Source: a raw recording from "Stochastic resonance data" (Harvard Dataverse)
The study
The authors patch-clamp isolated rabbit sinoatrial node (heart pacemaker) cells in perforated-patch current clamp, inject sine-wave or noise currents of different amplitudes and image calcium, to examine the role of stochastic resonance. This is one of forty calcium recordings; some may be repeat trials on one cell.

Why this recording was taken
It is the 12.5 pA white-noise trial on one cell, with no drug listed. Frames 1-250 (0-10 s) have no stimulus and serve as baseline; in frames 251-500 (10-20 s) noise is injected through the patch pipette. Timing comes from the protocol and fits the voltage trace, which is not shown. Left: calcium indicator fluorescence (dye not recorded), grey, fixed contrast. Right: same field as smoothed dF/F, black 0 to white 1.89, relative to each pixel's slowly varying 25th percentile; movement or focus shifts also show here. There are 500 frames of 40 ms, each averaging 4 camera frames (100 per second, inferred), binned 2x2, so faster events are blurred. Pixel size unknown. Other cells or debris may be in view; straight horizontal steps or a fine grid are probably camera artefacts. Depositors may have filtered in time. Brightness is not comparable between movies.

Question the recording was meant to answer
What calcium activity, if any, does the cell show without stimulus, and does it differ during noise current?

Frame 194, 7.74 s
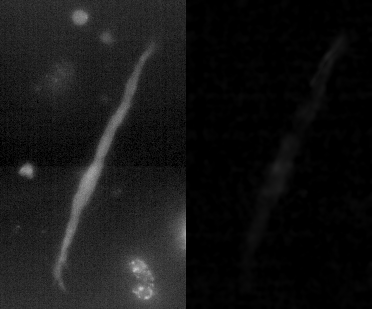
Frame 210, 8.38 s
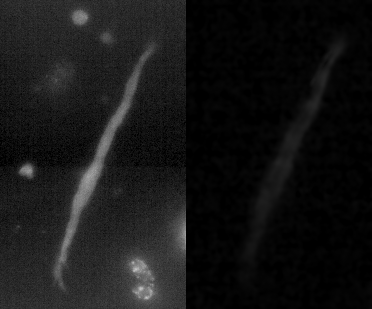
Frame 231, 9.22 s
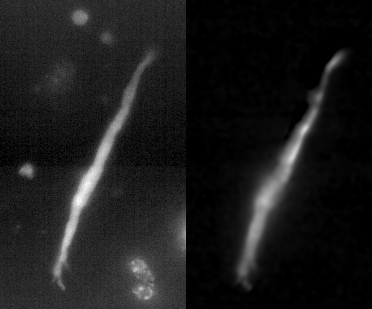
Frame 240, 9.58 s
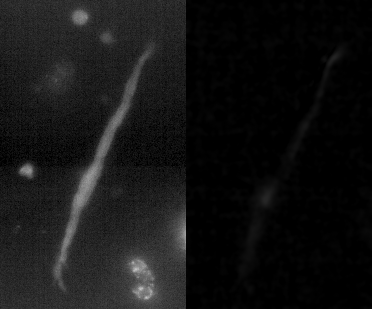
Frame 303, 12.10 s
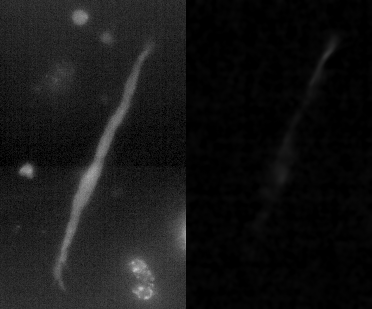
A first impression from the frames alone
Local releases recur as failed attempts, first near the time of the short beat interval, then again before the beat. Frames and notes: the one short interval is about 2.1 s. In each long pause, the first release in the wide middle comes about 2.0-2.3 s after the last onset (about 6.49, 10.66 and 15.2 s), and another appears about 2 s after the fifth onset (19.36 s). Beats then occur at about 4.3-4.7 s. Between them, low rises return at roughly sub-second spacing, for example about 11.3, 12.10 and 12.79 s. Inference: a slow calcium cycle may keep running while the membrane fails to fire, so long intervals resemble skipped beats. The spacing is irregular and events are few, so random release after a fixed recovery time explains much of it.

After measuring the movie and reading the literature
Calcium spot refires during a pacemaker cell's pauses
In one slow, irregular rabbit pacemaker cell, a spot in the middle releases calcium again about two seconds after each of four beats and then at irregular sub-second intervals with no beat, but the data do not show a steady two-second clock with skipped beats.

What is missing comes first: voltage was not available, so no release here can be shown to be a failed beat, and the test of a 2.1 s clock came out against it.

One cell beat five times in 20 s, with one interval of 2.06 s and three of 4.27-4.70 s. Six of the seven releases the reader timed are present. In 4 of 4 post-beat periods (three long pauses and the cut-off last one) the wide middle is quiet, then releases calcium 1.99-2.38 s after beat onset. These releases are small (dF/F 0.07-0.14) while the flanks change by at most 0.012. A blind search along the cell puts this site first or tied in 3 of 4; after the fifth beat another stretch leads by 0.08 s. At an 8% threshold the steady latency is lost. The site has the most release peaks, but only 12 of 110. Nine further releases follow about 0.56 s apart. Two of five beats begin at the site; three rise everywhere together.

So calcium cycling does continue without beats. A slow clock with skipped beats is not supported: the long intervals are 2.07, 2.28 and 2.07 times a single reference, p=0.080-0.095, and 0 of 2 other movies tested show such multiples. First latencies fit recovery followed by random release (p=0.20-0.35). Later spacing is unsettled: in some settings it is more regular than random (lowest p=0.011, uncorrected, n=7), so a noisy sub-second oscillator remains possible. Store recovery as the cause is inferred.

Three of five other movies, probably two cells, show small releases as the next event after some beats (4 of 7, 11 of 15, 2 of 21), at 0.44-1.08 s rather than 2 s, and not always local. A steady cell (614) has no pauses.

Data handling: the whole recording was used. Measurements come from the left panel after undoing its gamma, not from the smoothed dF/F panel. Each frame averages four camera frames with 2x2 binning, depth is projected, and depositors may have filtered in time. This could merge brief or neighbouring releases, so 'one site' may be several and spacing may look longer; it should not create a silence of about a second or its return. Debris, motion and off-cell controls do not explain it.

Nearest known work is PMC9730041, with failed attempts under adenosine, and PMC3695077, with post-beat silence and stochastic return in rabbit cells. What remains is an example with unusually long pauses and no drug listed.

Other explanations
(1) A persistent 2.1 s calcium cycle with skipped beats (about 0.06). For: 2 of 3 long intervals are 2.07 times the short one. Against: the third is 2.28 times; only one reference interval; p=0.080-0.095, n=3; 9 further releases follow about 0.56 s apart; 0 of 2 other movies tested show multiples.
(2) A noisy 0.5-0.9 s calcium oscillator after recovery (about 0.35, overlapping the best explanation). For: CV 0.41 with p=0.036-0.039 at dead time 0.12 s; at the 6% threshold mean 0.65 s, CV 0.31, p=0.011, 0.040, 0.072 for dead times 0.12, 0.20, 0.24 s. Against: p=0.15-0.28 at longer dead times with 3-4% thresholds; n=7-9; several thresholds tried without correction; autocorrelation weak (0.09-0.37) at differing lags.
(3) Membrane-led events (about 0.3, for the cell-wide bumps only). For: regions rise together near 7.9, 11.35, 12.15 and 16.6 s; site-to-far lag 0-0.12 s. Against, for first releases: flanks change by at most 0.012. Untested without voltage.
(4) Injected noise causes the pattern (about 0.1). Against: the 5-8 s pause precedes noise. For: 3 of the 4 latencies, and both beats that start at the site, fall in the noise period; the falling latency (monotone by chance 1/24) cannot be separated from time.
(5) Motion, illumination or camera artefact (under 0.02): against, debris, shift and absolute-grey controls.

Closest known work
Nearest: PMC9730041 (opened, passages): sinoatrial cells under adenosine; release period lengthens, releases fail to synchronise and give a 'missed' or 'failed AP attempt' (Fig 7D). Same: calcium release without a beat in irregular firing. Differs: adenosine; no one-site recurrence or interval test in the passages read. Left as new: only the example itself, one cell without drug, with several releases over 2-4 s pauses.
PMC3695077 (opened, passages): rabbit cells, 2D camera with perforated patch; a beat depletes the store and interrupts releases, which return stochastically; mean release period predicts cycle length. Differs: no multi-second pauses in the passages read; word search for 'same site' and 'hot spot' found nothing.
PMC13174630 (source, opened in part): coupled subthreshold calcium and voltage in dormant cells.
PMC8063038 (opened, passages): releases in dormant guinea-pig cells become larger and more rhythmic with cAMP.
PMC5612473 (opened, passages): release period tied to cycle length at 0.3-0.4 s.
PMC4337365 (opened, passages): review of dysrhythmic firing.
PMC6402562 (Kim 2018, dysrhythmic single cells): could not be opened; known only by its reference, and may be closer.

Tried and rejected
2.1 s multiples: p=0.080-0.095, n=3. The multiples test in a check redrew random numbers for each trial period, so its p values are wrong and unused. Memoryless after dead time: first-latency range p=0.20-0.35, not rejected, n=4; later spacing rejected only in some settings (p=0.011-0.040 at the 6% threshold, dead time 0.12-0.20 s; p=0.036-0.039 at 3-4%, 0.12 s), with no correction for settings tried. My first draft said one site leads in all four; that rested on a region and frames picked from its own peaks, and the blind search gives 3 of 4. Quiet windows were chosen by eye; fixed thresholds were added. The 1.0 s gaps in 614 come from my amplitude cut; all events there are 0.44-0.56 s apart.

